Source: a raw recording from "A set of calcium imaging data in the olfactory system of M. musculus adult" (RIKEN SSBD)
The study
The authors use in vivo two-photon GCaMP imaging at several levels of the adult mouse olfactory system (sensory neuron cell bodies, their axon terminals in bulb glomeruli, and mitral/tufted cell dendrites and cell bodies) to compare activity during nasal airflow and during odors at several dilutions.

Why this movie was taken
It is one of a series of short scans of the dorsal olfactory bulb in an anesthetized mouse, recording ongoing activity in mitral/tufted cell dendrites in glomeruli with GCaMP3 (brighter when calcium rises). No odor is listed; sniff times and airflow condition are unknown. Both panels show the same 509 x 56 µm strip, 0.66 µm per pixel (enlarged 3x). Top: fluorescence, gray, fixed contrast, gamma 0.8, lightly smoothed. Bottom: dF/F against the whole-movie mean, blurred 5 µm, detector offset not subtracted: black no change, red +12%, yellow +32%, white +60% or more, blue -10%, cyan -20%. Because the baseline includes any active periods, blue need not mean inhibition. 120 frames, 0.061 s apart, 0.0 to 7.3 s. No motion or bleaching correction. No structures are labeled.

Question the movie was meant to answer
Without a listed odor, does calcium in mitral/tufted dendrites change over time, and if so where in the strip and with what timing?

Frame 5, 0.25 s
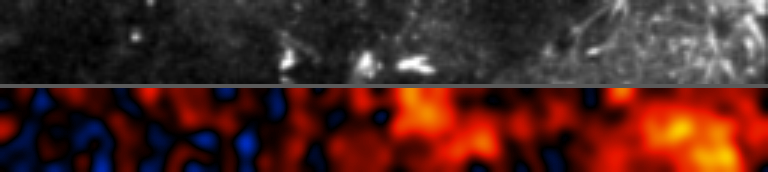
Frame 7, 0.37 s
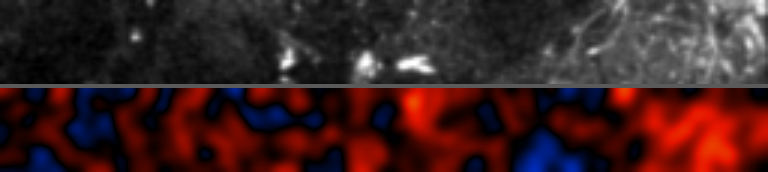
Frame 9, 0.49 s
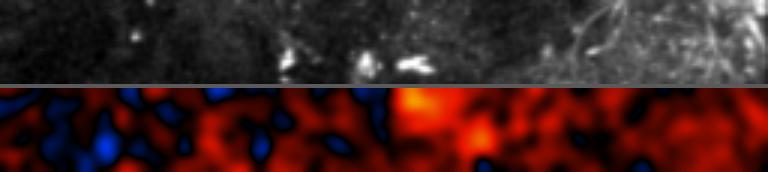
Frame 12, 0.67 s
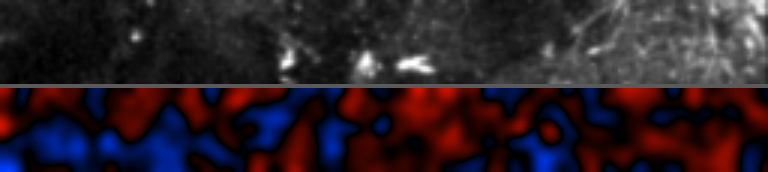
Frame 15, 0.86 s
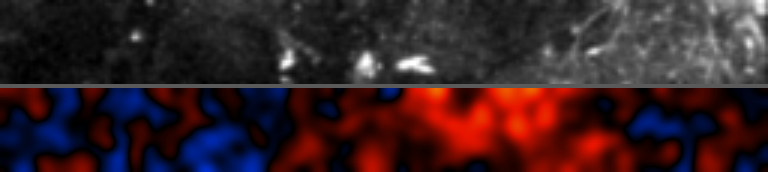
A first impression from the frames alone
Mid-strip calcium events seem to fall into three repeating spatial patterns, not one fluctuating patch. Seen: at 0.25, 0.49, 2.45 and 4.72-4.78 s the rise sits mainly beside the compact structure, in a similar diagonal pair of hot patches that stop sharply on the far side. At 2.88, 3.68-3.74 and 5.21 s only the near margin of the first tuft and the dim neuropil just outside it rise, again over similar ground. At 0.86, 1.23, 6.56 and 6.87 s both rise together. The leading side also switches: compact-structure side at 0.80 s, margin side at 1.10-1.17 s. Inference: two adjoining tufts, or two subsets of dendrites, have separate inputs that are only sometimes recruited together. The notes suggest several tufts but do not sort the events into repeating patterns. The later events are near noise level.

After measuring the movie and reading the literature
Neighboring smell-relay patches flicker partly independently without odor
In one 7-second recording from an anesthetized mouse with no listed odor, two nearby patches of olfactory-bulb dendrites brightened sometimes separately and sometimes together, as two neighboring glomeruli with partly separate ongoing activity would.

Mitral and tufted cell dendrites gather in glomeruli, each fed by one type of sensory neuron. Neighboring glomeruli can differ in ongoing activity even without an odor.

What counts against the claim comes first. Three kinds of event are not shown: clustering 17 events is inconclusive. Ten of 11 events named by the reader fit their pattern, but they were picked by eye and four fall in the excluded opening 1.65 s; afterwards 6 of 7 fit. The one at 6.87 s is mainly the mid-strip patch. A pick-free count finds only two runs in each direction.

What is seen is narrower: two sources. After the opening, one patch plus noise does not explain the data (0 of 500 shuffles; surrogate limit 6.7 against 17.0). A dim mid-strip patch, A, opposes a wedge, B, along the tuft margin. The maps recur in both halves, although the held-out test passes narrowly. The result also appears in the gray images without the 5 um blur or color scale, so that processing did not create it. The four pick-free runs compare with 0.0025 expected from one source. The three patterns are A, B and A plus B, not three separate kinds. The tuft core varies apart from both.

Lateral motion explains 17-25% of variance but not the second component. Axial motion remains open: tuft-core and left-strip sharpness do not follow the A-B contrast, but sharpness right at the margin follows B (0.58), which either B's own brightening or local focus change could cause.

Three companion movies, of other fields, all have several above-noise patches; two are clearly tiled. Seven of eight neighboring pairs over four movies correlate at about 0.3 or less after noise correction; one reaches 0.44. The A/B events themselves cannot be replicated there.

The likely reading (inference, about 70%) is two glomeruli with partly shared ongoing activity. Separate inputs are untested. Breathing pace is supported in 5 of 12 patches, including B but not A, and without a breathing trace.

The nearest paper I opened, PMC13116878, already describes glomerulus-specific basal activity that is uniform within a glomerulus; PMC7378796 describes sniff-locked calcium without odor. The probable source, Iwata and colleagues 2017, could not be opened. What is left is an event-by-event listing in one short strip. A hint that B follows A is weak (p=0.03 uncorrected). An odor map, z-stack and breathing trace would settle it.

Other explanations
1. Two dendrite subsets within one glomerulus, about 14%. For: B is at the edge of a continuous-looking tuft. Against: A and B are about 37 binned px (74 um) apart with a dim gap; companion fields show glomerulus-sized tiling.
2. Axial (z) motion, about 8%, not excluded. For: sharpness of the margin strip (x 190-210, overlapping B) correlates 0.58 with B and -0.31 with A-B, and a dendrite inside B follows B (r 0.78). Both are also expected if B's own dendrites brighten. Against: sharpness of the tuft core and left strip does not follow A-B (r 0.07, 0.07; shift p 0.58, 0.53), a blur control changes sharpness by 36%, and the bright spot at left does not rise with A or B (r -0.24, -0.16). A local axial movement or tilt could escape these.
3. Lateral motion, about 4%. For: regressors explain 25% of A, 17% of B and 19% of A-B variance; the first eigenvalues fall from 41.5 and 17.0 to 26.6 and 11.1. Against: the second component survives (0 of 500; cosine 0.94) and event signs mostly survive.
4. Noise, blur or selection by eye, about 2% for two sources. Against: gray-data repeat, held-out test (narrow), pick-free count. Single small late events remain weak.
5. Out-of-focus light may supply the shared part but not the contrast; compatible with the main explanation.

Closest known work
Nearest opened: PMC13116878 (passages): glomerulus-specific basal activity in mouse bulb, uniform within and different between glomeruli, with ongoing fluctuations at 8 Hz sampling, partly airflow driven and reduced by anesthesia. Same: the glomerulus as unit of ongoing activity. Differs: mainly awake, ratiometric baseline maps. What is left as new: only the event-by-event account of A, B and both in one 7 s strip.
PMC7378796 (passages): sniff-locked calcium without odor in OSN glomeruli and M/T cells under anesthesia. Differs: inhalation averages, GCaMP6f, somata rather than M/T tufts.
Iwata et al. 2017 (not opened; no PMC id found): probable source, known here through citations.
PMC3166066 (search abstract only): sensory-neuron source of spontaneous M/T activity, rat electrophysiology.
PMC5890244 (search abstract only): sister M/T cells differ in odor responses; relevant to rival 1.

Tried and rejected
Three discrete classes: inconclusive, 17 events. Sub-patches in A: not reproducible. One source plus noise: rejected. Lateral motion: rejected as sole cause, with a recovered positive control (0.3/0.2 px recovered as 0.34/0.23). Axial motion: tested by proxy only, one adverse local correlation. Breathing rhythm in every patch: fails in 7 of 12. A-to-B propagation: not accepted. Stable A-B breathing phase: changes from -26 to +43 degrees between parts. A small stray spot in the first A mask was removed before; the event values in a check used masks that could include it.

